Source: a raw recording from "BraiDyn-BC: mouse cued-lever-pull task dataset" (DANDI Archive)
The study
The collection links wide-field calcium imaging of mouse neocortex to behaviour over 15 sessions in which head-fixed mice learned a tone-cued lever pull for water. The same mice were also imaged at rest and, after training, under anaesthesia during sensory stimulation.

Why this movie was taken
It is one of the sensory-stimulation recordings, and this excerpt was not chosen for what it shows. Male VGluT1-Cre::Ai162 mouse VG1-GC#48, 198 days old, anaesthetised, head-fixed. GCaMP6s in excitatory neurons reports population calcium activity, not single cells, across the dorsal cortex through the intact skull. Olfactory bulbs are at top, visual cortex at bottom, left hemisphere on the left; the picture may be rotated or mirrored. Left panel: blue-excited fluorescence, fixed contrast. Right panel: blue minus violet dF/F (blood-flow correction; some vessel signal remains), against each pixel's 25th percentile in this clip, -5.2% (black) to +20.1% (white). 199 frames, 0 to 59.4 s, 9 raw frames averaged into each, about 0.3 s apart; faster changes are blurred. Motion-corrected by the authors; no bleaching correction stated. Scale not recorded. Stimuli: white noise 3.9-4.9 and 38.8-39.8 s; right whisker pad 12.6-13.6 and 48.0-49.0 s; flashing light to left eye 29.8-30.8 s. No behavioural video.

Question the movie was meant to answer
Does cortical activity change around each stimulus, where and when, and how does it compare with activity at other times?

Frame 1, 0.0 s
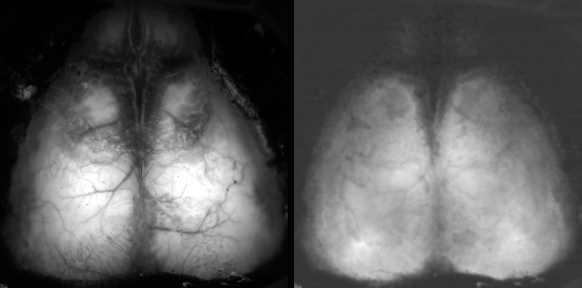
The dorsal cortex of an anaesthetised mouse is already active across both hemispheres, almost four seconds before the first stimulus. Its excitatory neurons carry GCaMP6s, which brightens as calcium enters during spiking and synaptic drive; each point pools many cell bodies and neuropil, probably weighted toward the upper layers. Thalamic input reaches primary sensory areas, and corticocortical and callosal axons spread activity onward and across the midline. The experiment will test these routes: sound should engage auditory cortex at the lateral edge, right whisker deflection the left barrel cortex, and left-eye light mainly the right visual cortex.

At this moment dF/F is well above each pixel's low reference over nearly the whole cortex, strongest in posterolateral, visual-area cortex and in paired patches beside the midline at mid-length. The olfactory bulbs stay near baseline. This rough bilateral symmetry fits a spontaneous, callosally coordinated event, probably an up state of the slow oscillation typical of anaesthesia. One frame cannot show whether it is rising or decaying. The clip begins well into the recording, so bleaching at light onset should matter little, but leftover blood-volume signal, as the faint vessel outlines suggest, could add to it. Any evoked response must therefore be judged against large ongoing activity.

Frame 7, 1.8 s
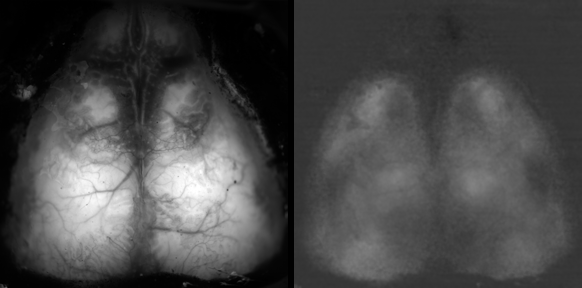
The cortex finishes one spontaneous bilateral event, all before any stimulus. Excitatory populations were still recruiting at the start: dF/F climbs to a peak at about 0.3-0.9 s in posterolateral visual-area cortex of both hemispheres. The paired patches beside the midline stay high until about 0.9 s, the left one stronger, while anterolateral cortex has already dimmed. Activity then collapses across medial and posterior cortex between 0.9 and 1.5 s. This rise and fall rules out bleaching as the main cause.

So widespread a fall suggests a shift toward a down state, when recurrent excitation fails and neurons fall silent together; GCaMP6s unbinds calcium slowly, so spiking probably stopped before the signal did. Anterolateral frontal cortex does not join the fall: it brightens slightly on both sides by 1.5 s and holds at 1.8 s. Posterior medial cortex is now low, and the paired mid-length patches are dimmer than before but still stand out from their surroundings. The event therefore seems to end in the back first and linger in front, perhaps because activity travelled forward, perhaps because frontal circuits were recruited later. The cortex as a whole has not become silent.

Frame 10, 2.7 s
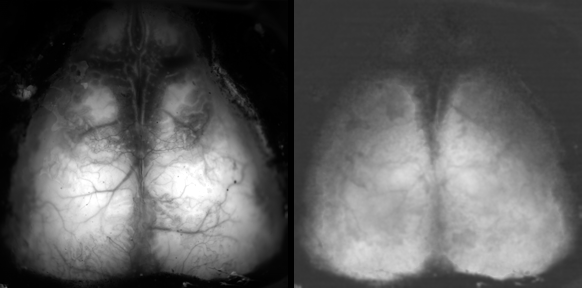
The cortex enters a second, stronger spontaneous event, still more than a second before the first sound. The paired mid-length patches beside the midline lead: by 2.1 s they brighten and widen about equally on the two sides, while frontal and posterolateral cortex hold or dim slightly. From 2.4 s excitatory populations across both hemispheres join steeply, and by 2.7 s posterior visual-area cortex matches or exceeds the patches. Anterolateral frontal cortex hardly joins; its signal stays weak and flat through the rise.

The event grew from medial, mid-length cortex and then engaged posterior areas, while the frontal activity of 1.5-1.8 s faded without spreading. It is probably a new up state, with recurrent excitation igniting locally and corticocortical and callosal axons recruiting the rest. A shared thalamic drive could also produce such near-synchrony, and 0.3 s averaging with slow GCaMP6s kinetics cannot separate a travelling wave from staggered local onsets. Sharper vessel outlines mark unequal signal over vessels, but a rise this fast is mostly neuronal.

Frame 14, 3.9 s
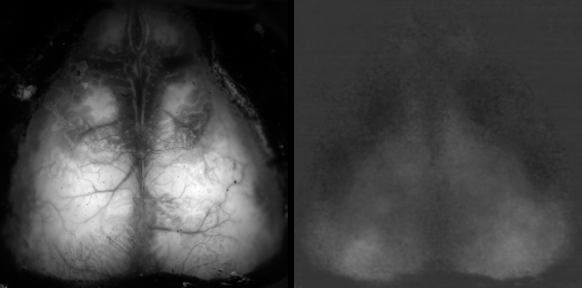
The cortex leaves its second up state just as the first white noise begins, and the populations switch off in order. Excitatory activity in posterolateral visual-area cortex peaks near 3.0 s in two focal patches, one per hemisphere, while anterolateral frontal and lateral cortex, which were recruited only weakly, are already dimming. The decline then moves inward and backward, leaving the medial mid-length cortex and visual areas active at 3.3-3.6 s and only weak visual patches by 3.9 s.

Recurrent excitation probably fails first where recruitment was weakest, through adaptation, synaptic depression or inhibition. Larger calcium loads and slow GCaMP6s decay could also prolong the visual signal. A frontal-to-lateral band now sits below its low reference, fitting a deep down state, though incompletely corrected blood volume could contribute. No auditory response is visible yet; the sound has barely begun, and reaches a cortex that is mostly quiet.

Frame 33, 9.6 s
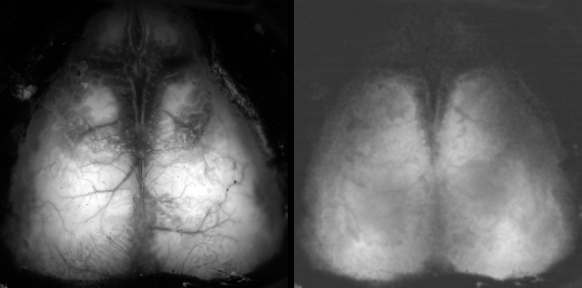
Excitatory populations go through another up-down cycle and enter a stronger up state by 9.6 s, almost five seconds after the sound ended. About 0.6 s into the noise, from 4.5 s, activity rises again in medial and posterior cortex of both hemispheres, peaking near 5.1 s; frontal cortex joins only then, and the lateral edges, where auditory cortex should lie, stay weaker. The sound may have helped trigger this up state through thalamus or arousal pathways, but similar events occurred without it, so no specific auditory response is shown.

Activity then fades, leaving paired foci at 6.6 s in probable somatosensory-parietal cortex, perhaps coordinated by callosal axons. By 7.8 s these too are gone and the posterior cortex is far below reference, making the 3.9 s silence look shallow; delayed blood-volume change may exaggerate this trough.

The restart runs from front to back: anterolateral frontal populations switch on at 8.1 s while the rest is still dark, the visual patches remain below reference at 8.4 s, and most regions are active by 8.7 s, more weakly around the former foci, possibly from local refractoriness. Such an order fits a backward-travelling wave. At 9.6 s activity is strongest in medial mid-length and posterolateral visual-area cortex, again without a stimulus.

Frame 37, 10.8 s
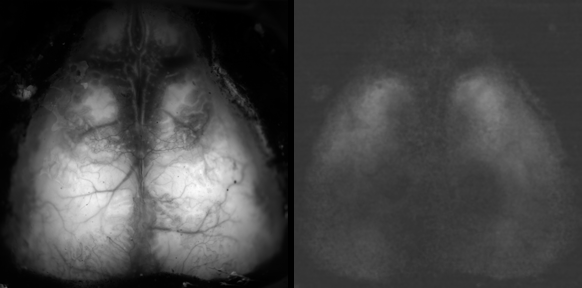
The cortex shuts down its fourth-cycle up state within about 1.2 s, but the excitatory populations fall silent in a different order from the one at 3.9 s, and activity shifts forward as they do. The probable somatosensory-parietal zones that held the late foci at 6.6 s were already weak, and they dim first, most clearly on the right by 10.5 s. Medial mid-length and visual cortex then collapse despite their strong recruitment. Anterolateral frontal cortex, probably motor-related, does the opposite: its dF/F climbs from about 5% at 9.6 s to 8-9% at 10.5 s, on both sides, and it is the brightest region at 10.8 s, with only faint visual remnants left.

This weakens my suggestion that activity fails first where recruitment was weakest, because frontal cortex was relatively dim at 9.6 s yet outlasts the rest. A rise in front while the back falls suggests an anteriorly travelling wave, though delayed local recruitment could look the same. The parietal zones may be partly refractory through adaptation or synaptic depression. Silenced areas sit near reference, shallower than at 7.8 s, and no stimulus is present; whisker deflection is almost 2 s away.

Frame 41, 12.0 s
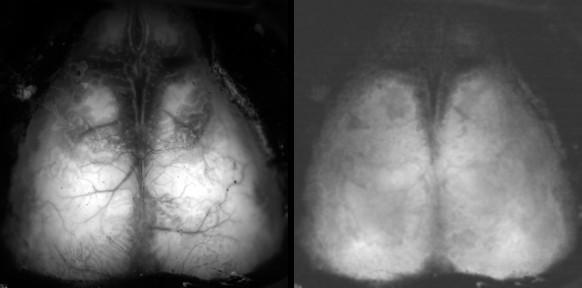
The cortex ignites a fifth up state from paired foci beside the midline, about 0.6 s before whisker deflection. At 11.1 s excitatory populations there brighten, more on the right, while frontal activity is still fading. Both hemispheres are recruited by 11.4 s, with left lateral cortex lagging, and dF/F then climbs steeply. By 12.0 s posterolateral visual cortex is strongest and the left focus outshines the right.

The foci overlap parietal zones that went quiet first, so my suggestion that these stayed refractory looks wrong. Early silence may instead have let them recover first from adaptation or synaptic depression. A paired medial start also preceded the 2.7 s event, hinting at a favoured initiation zone, although shared thalamic drive could ignite both sides. Because frontal cortex had not fully dimmed, the cortex was never uniformly silent.

With no stimulus yet, this event sets a high, rising baseline that could mask or shrink a left barrel response.

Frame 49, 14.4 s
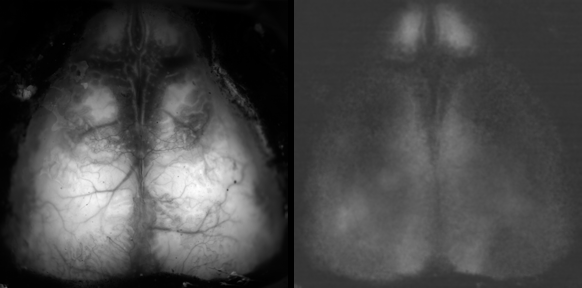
Right whisker stimulation engages left lateral cortex, probably barrel cortex, on top of a renewed up state. The fifth event fades from 12.3 s and is lowest as the stimulus begins; within 0.3-0.6 s of onset, at 12.9 s, excitatory populations in both hemispheres rebound without first falling silent. The left lateral focus leads this rebound, already well above its right counterpart at 12.9 s, is strongest of all by 13.2-13.5 s at about 16% dF/F against 10% on the right, and still outlasts its surroundings at 14.4 s. This timing and side fit crossed trigeminal-thalamic input, perhaps with callosal spread to the weak right counterpart, and the ongoing activity did not mask it as I feared. The broader rebound comes only 1.2 s after the previous peak, so it may be a triggered up state, but a spontaneous one remains possible from a single trial.

Both olfactory bulbs brighten from 13.5 s and are still rising at 14.4 s while most of the neocortex collapses, leaving the left focus and faint medial strips. Their late, bilateral response suggests mitral and tufted cells driven by breathing, or by airflow if the stimulus was a puff, rather than neocortical spread.

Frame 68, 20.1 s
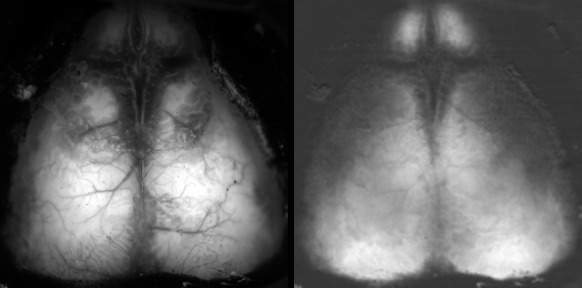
The cortex keeps cycling without a stimulus, passing through a weak up state and two stronger ones. The left barrel focus brightens again with the weak event at 15.0 s and is gone by 15.6 s. At 15.3 s excitatory populations in medial mid-length cortex lead while right visual cortex stays dim. By 16.2 s posterior cortex is silent, with visual patches below reference, deepest on the right, yet frontal and anterolateral cortex is active. That frontal activity bridges into the next event: medial cortex joins at 16.8 s and the visual patches last, at 17.1 s. Medial and posterior cortex dominate at 17.4-17.7 s, and frontal cortex brightens a second time by 18.3-18.6 s as posterior medial cortex fades. Activity thus seems to move back and then forward, though staggered local recruitment remains possible. After the trough at 18.9 s, visual cortex rises early and is strongest at 20.1 s, so its earlier weak participation was temporary.

The olfactory bulbs keep brightening to about 18 s and then hold a plateau, largely independent of the neocortical cycle. This is too long for GCaMP6s decay, so a brief airflow response does not suffice; sustained breathing-driven or odour input is more likely. Their fluorescence rises by a similar amount before blood-flow correction, so blood volume can contribute little.

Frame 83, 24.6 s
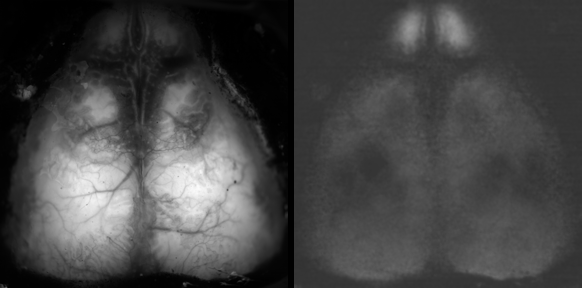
The cortex runs three successive up states without fully shutting down between them, then falls nearly silent together. After the 20.1 s event, excitatory populations in medial mid-length and posterolateral visual cortex stay partly active at 21.0 s, and a broad rebound by 21.6 s includes frontal cortex. Visual and medial cortex dominate, more on the right at 21.9 s and more on the left in visual cortex at 22.2 s. At 23.1 s an anterolateral-to-lateral band drops to or below reference while medial and visual areas persist. A somewhat weaker event peaks at 23.7 s, again in visual and medial cortex, becomes more uniform at 24.0 s as frontal cortex catches up, and collapses by 24.6 s.

Residual activity, or slow GCaMP6s decay, bridges the gaps; the smaller final event may reflect accumulated adaptation or synaptic depression. Paired lateral dips, deeper on the left, lie in probable somatosensory cortex, though blood volume may contribute. Frontal and lateral cortex dims first at 21.0 and 23.1 s but is recruited last at 24.0 s, so no single spatial order holds.

The olfactory bulbs hold their plateau until about 22 s and then slowly dim, suggesting their sustained drive is waning. No stimulus is present.

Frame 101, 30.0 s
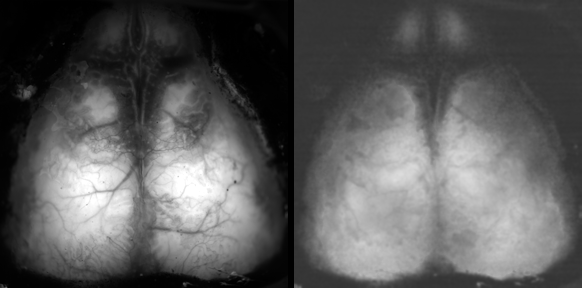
The cortex drops into a deep, widespread down state, restarts from the front twice, and is already deep in a strong up state when the light comes on. By 25.5 s dF/F is below reference across both hemispheres, probably from adaptation after the run of events, with delayed blood volume perhaps deepening it. At 26.4 s anterolateral frontal populations reactivate while posterior cortex sinks further; most of the cortex is recruited by 27.3 s. This event fades by 28.5 s, and at 28.8 s frontal and lateral populations, stronger on the left, lead again. This front-to-back order shows that the medial initiation zone I favoured is not fixed.

Paired probable somatosensory-parietal zones are among the deepest at 26.4 s and join weakly at 27.3 s, yet overlap the brightest foci at 30.0 s, so any refractoriness is short-lived.

Visual patches lag at 29.1 s, rise steeply by 29.4-29.7 s, and are strongly active by 30.0 s. Light began only 0.2 s earlier, after this rise was under way, and activity is bilateral without a clear right visual bias, so a crossed visual response is not shown. The olfactory bulbs keep fading.

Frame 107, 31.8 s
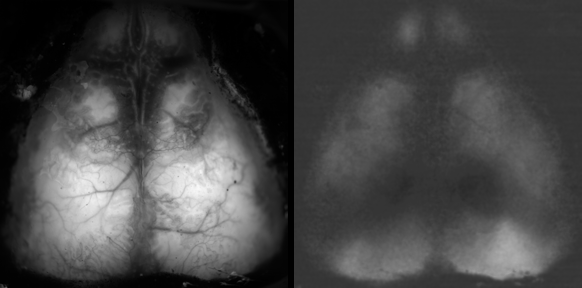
The light-stimulated cortex now shows a probable crossed visual response, but it emerges only as the ongoing up state collapses. That event peaks at 30.3 s across medial, parietal and visual areas, then fades through 30.9 s. Right visual cortex then brightens again from 31.2 s into a distinct focus by 31.5 s and stays strong at 31.8 s, with a weaker left counterpart. The right focus exceeds the matching left site by 6-7% dF/F, more than twice any earlier right bias there. A rise while adjacent parietal cortex falls rules out slow GCaMP6s decay alone. The side fits left-eye input crossing to the right thalamus and cortex, and the left patch may reflect callosal spread, uncrossed retinal input or stray light.

The focus appears about 0.4 s after the light ended, so it may be an offset response or a delayed rebound once recurrent activity releases the circuit; an earlier onset response could have been masked. A spontaneous visual event remains possible from one trial.

Meanwhile, medial and parietal populations fall silent first, dipping below reference on both sides by 31.8 s, while frontal and anterolateral cortex brightens to about 9% at 31.2 s before fading, another late frontal burst like that at 10.5 s.

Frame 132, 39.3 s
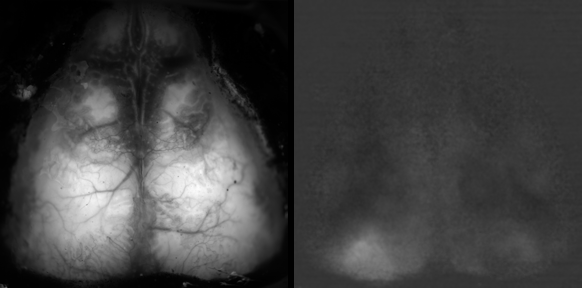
The cortex passes through two deep down states around one weaker event, then reactivates from front to back just before the second noise. By 33.0 s the visual focus is gone and nearly all the neocortex is below reference. A dim, unusually uniform up state follows at 34.2-34.8 s and fades by 35.4 s, probably reflecting incomplete recovery. The trough from 36.9 to 37.8 s is the deepest so far; blood volume may exaggerate it.

At 38.1 s frontal and anterolateral populations are active while paired parietal and visual zones remain dark. Most of the cortex is weakly recruited by 38.4-38.7 s, before the sound, and then declines. Left visual cortex alone keeps rising, to about 10% dF/F at 39.0 s, and at 39.3 s is the strongest focus, with a weak right counterpart. The recovering visual circuit may be rebounding, or receiving a posteriorly travelling wave. The noise is 0.5 s old, but the lateral edges show no clear auditory focus; a cross-modal effect is possible but unproven.

This one-sided visual focus without light shows that such asymmetry can arise in the other hemisphere spontaneously, which weakens my crossed-response reading at 31.8 s. The olfactory bulbs have returned to baseline, so their prolonged drive has ended.

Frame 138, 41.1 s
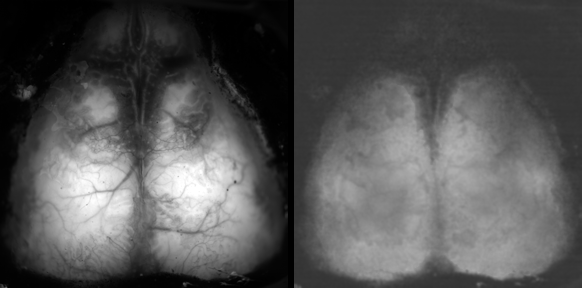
The cortex falls silent and then ignites a strong up state that sweeps from front and sides toward the back. The left visual focus fades by 39.9 s without recruiting its neighbours, so it looks more like the tail of the previous event than the start of a new one. Frontal and lateral populations switch on in both hemispheres by 40.2 s, faintly earlier on the left, while midline and visual cortex stay below reference. Activity reaches most of the cortex by 40.8 s, with right visual cortex last, and is high and fairly even by 41.1 s.

This is the clearest ordered spread so far, consistent with excitation relayed through corticocortical axons, although staggered thalamic drive could produce it too.

The broad ignition begins over a second after noise onset, too late for a direct auditory response. Delayed triggering by sound or its offset remains possible, but the first noise accompanied a medial-posterior pattern, so the two trials share no spatial signature. The olfactory bulbs stay near baseline.

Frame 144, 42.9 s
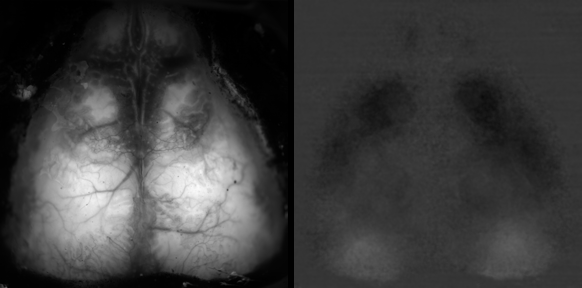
The up state passes through the cortex as an ordered front-to-back sequence, in both switching on and switching off. Frontal and anterolateral excitatory populations are already dimming at 41.4 s, while medial mid-length and visual cortex are still gaining activity. Medial and visual cortex peak last, together at 41.7 s, with the left visual focus established slightly before the right and both reaching about 20% dF/F. These regions then fall together, and by 42.9 s only faint paired visual patches remain beside a frontal-to-lateral band below reference.

The matching order of onset and decline strengthens the travelling-wave reading: each region probably fires for a limited time before adaptation, synaptic depression or inhibition ends it. The visual patches fall steadily after their strong peak, so slow GCaMP6s decay could explain much of what lingers. Blood volume may deepen the frontal trough.

The decline closely repeats the one at 3.0-3.9 s, before any sound, so a noise-specific effect looks less likely. The visual activity here is nearly equal on the two sides and rises together with adjacent medial cortex, unlike the right-sided focus at 31.8 s, so it says little about that crossed response.

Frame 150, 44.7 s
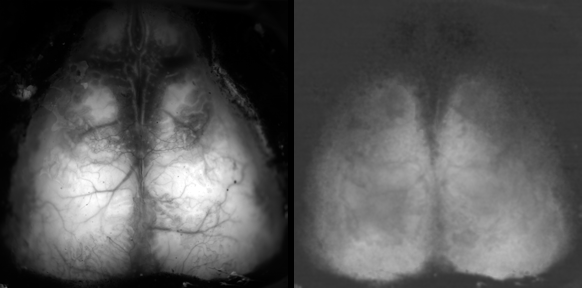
The cortex falls fully silent, then launches another strong up state from its front and sides, about four seconds after the noise ended. The visual patches fade by 43.2 s, and by 43.5 s both hemispheres are below reference. By 43.8 s left lateral cortex, probably somatosensory, brightens first as frontal cortex recovers. At 44.1 s it is the strongest focus, with a weaker right counterpart, while visual cortex stays dark. Most regions are recruited by 44.4 s; at 44.7 s medial and visual populations dominate, while anterolateral cortex, especially on the right, is already dimming.

This repeats the previous cycle's front-to-back order without a stimulus, so the travelling-wave reading gains support. Recurrent excitation probably ignites where recovery is earliest, and corticocortical axons relay it backward, though thalamus could stagger it.

The left-dominant lateral focus lies clearly anterior to the whisker-trial focus of 13.5 s, close to where left lateral cortex led at 28.8 s, and its left excess is only about 2% dF/F against 6% then. It therefore looks like a recurring ignition site rather than a copy of the whisker response, and leaves that reading standing; the 48.0 s trial will test it.

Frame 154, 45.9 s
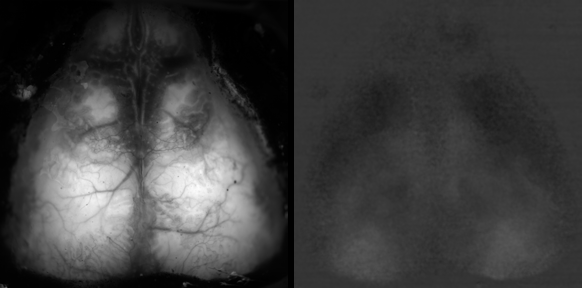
The cortex completes this up state and shuts down from front and sides toward the back, with no stimulus present. As anterolateral frontal populations keep dimming, visual cortex gains a last burst, peaking at 45.0 s in one focus per hemisphere; medial mid-length cortex also brightens slightly. Excitatory activity then falls everywhere, with frontal and lateral cortex leading. By 45.9 s only faint paired visual patches remain, while an anterolateral band lies below reference on both sides, probably a down state deepened by residual blood-volume signal.

This closely matches the declines ending at 3.9 and 42.9 s. However, the early event grew from medial cortex rather than the front, so a fixed active time after a travelling onset, as I proposed at 42.9 s, is not enough. Regional differences in adaptation, inhibition or thalamic support may also set the order, though frontal cortex outlasted the rest at 10.8 s. Slow GCaMP6s decay probably prolongs the visual remnants.

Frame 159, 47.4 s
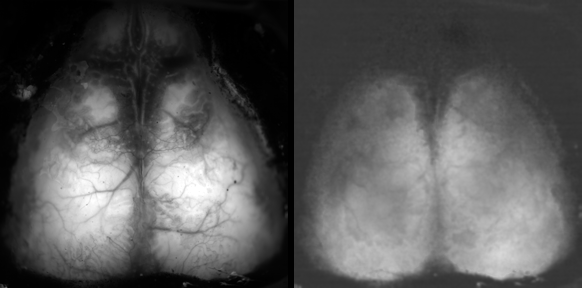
The cortex falls silent for barely half a second, then ignites another strong up state, again without a stimulus. The visual remnants are gone by 46.5 s, leaving paired parietal zones and anterolateral frontal cortex below reference. By 46.8 s medial cortex just in front of mid-length, right lateral and posterior populations are recruited almost together, while the parietal zones and part of right visual cortex lag and anterolateral frontal cortex stays weak. By 47.4 s right posterolateral visual cortex is strongest and the parietal gaps have largely filled.

The front-to-back order of the last two cycles therefore does not hold here. Near-simultaneous recruitment fits several local ignition sites or shared thalamic drive, though a fast wave could be blurred. The late parietal zones may recover slowly from adaptation, or be held back by inhibition. They are the same zones that held the leading foci at 11.1 s, so one circuit can start one event and join another late, which argues against a fixed rank in recovery.

Whisker deflection, 0.6 s away, will again meet a high, rising baseline.

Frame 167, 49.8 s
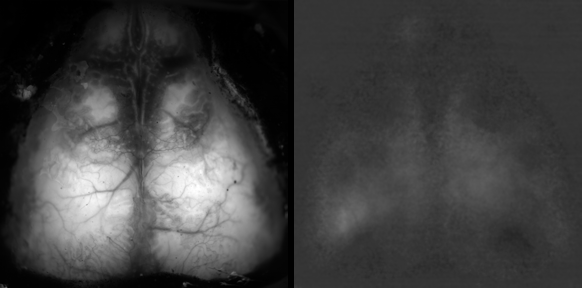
Right whisker stimulation again engages left lateral cortex, probably the posterior barrel field, at the same site as in the first trial. The spontaneous up state peaks at 47.7 s in visual cortex, mainly on the right, and is fading when the stimulus begins at 48.0 s. By 48.3 s, about 0.3 s after onset, a left lateral focus emerges even though lateral activity had favoured the right until then. By 48.6-48.9 s excitatory populations rebound broadly, but this focus, at about 15% dF/F against 8% on the right, and paired medial-parietal patches now dominate while visual cortex weakens. When the cortex collapses, the left focus persists to 49.8 s beside a diffuse right parietal remnant, and right visual cortex dips below reference.

Repetition of the rapid onset, the rebound and the outlasting left focus makes a crossed trigeminal-thalamic drive likely, with callosal or recurrent circuits spreading the rebound. Both rebounds followed the previous peak by only 1.2 s, the shortest intervals so far, so the stimulus probably triggered them too. Two trials still limit this, and slow GCaMP6s decay may prolong the focus.

The left olfactory bulb brightens by only about 1% from 48.9 s, within its ordinary fluctuation, so the earlier bulb response is not clearly repeated.

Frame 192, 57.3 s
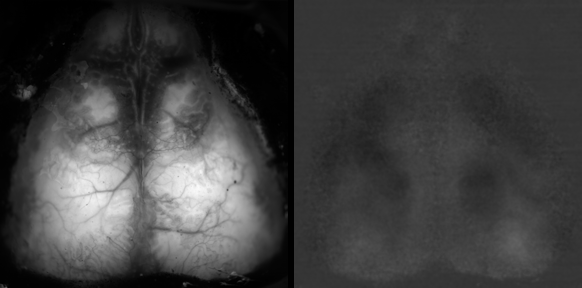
The cortex returns to its slow oscillation after the whisker trial, completing two up-down cycles without a stimulus. The left lateral focus is gone by 51.0 s, when both hemispheres are far below reference and visual cortex, mainly the right, is among the deepest. Excitatory populations are broadly active again by 52.2 s, with paired anterolateral gaps in probable somatosensory cortex. By 53.4 s activity has narrowed to two strong visual foci, larger on the right.

After another deep, nearly uniform trough at 54.9 s, perhaps exaggerated by blood volume, the cortex restarts from front to back: anterolateral frontal populations lead at 55.5 s, the parietal and visual zones are still dark at 55.8 s, and a broad up state is present at 56.1 s. It is weaker in the parietal zones, which fall slightly below reference by 57.3 s while faint visual patches remain, again mainly right. Those circuits probably recruit less or end sooner through inhibition or adaptation.

A right-weighted visual focus without light is a caution for my crossed-response reading at 31.8 s, but its right bias is only about 3% dF/F, half that after the light. The olfactory bulbs show only faint, patchy signal, so the first trial's sustained response did not recur, making its link to whisker stimulation less certain.

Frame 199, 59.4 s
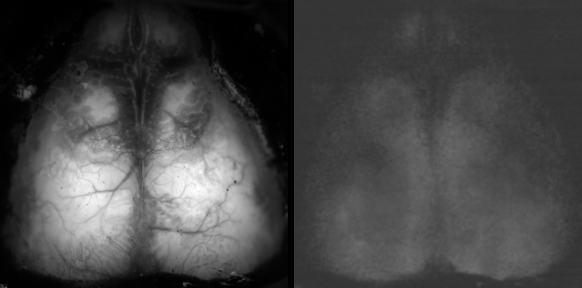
The cortex drops into one more brief down state, then ignites a last spontaneous up state almost everywhere at once. Both hemispheres are below reference by 57.9 s. At 58.2 s a faint band across parietal and posterior-medial cortex, reaching the right parietal zone that was among the first and deepest to go dark, is slightly brighter than its surroundings, while visual and lateral cortex, especially on the left, stay low. Activity is widespread by 58.8 s, strongest in medial and posterior populations, and is fading everywhere by 59.4 s.

My suggestion at 57.3 s that parietal circuits recruit less is therefore not general: early silence may let them recover early from adaptation. The left lateral zone also went dark early yet restarts late, so local inhibition or thalamic drive probably matters too.

The bulbs brighten faintly, mainly the left, without a stimulus. Across the clip, spontaneous cycles match or exceed any evoked change in size; what stands out is location. The repeated left lateral focus after right whisker deflection is the firmest specific response, and the right visual focus after left-eye light is a plausible one.

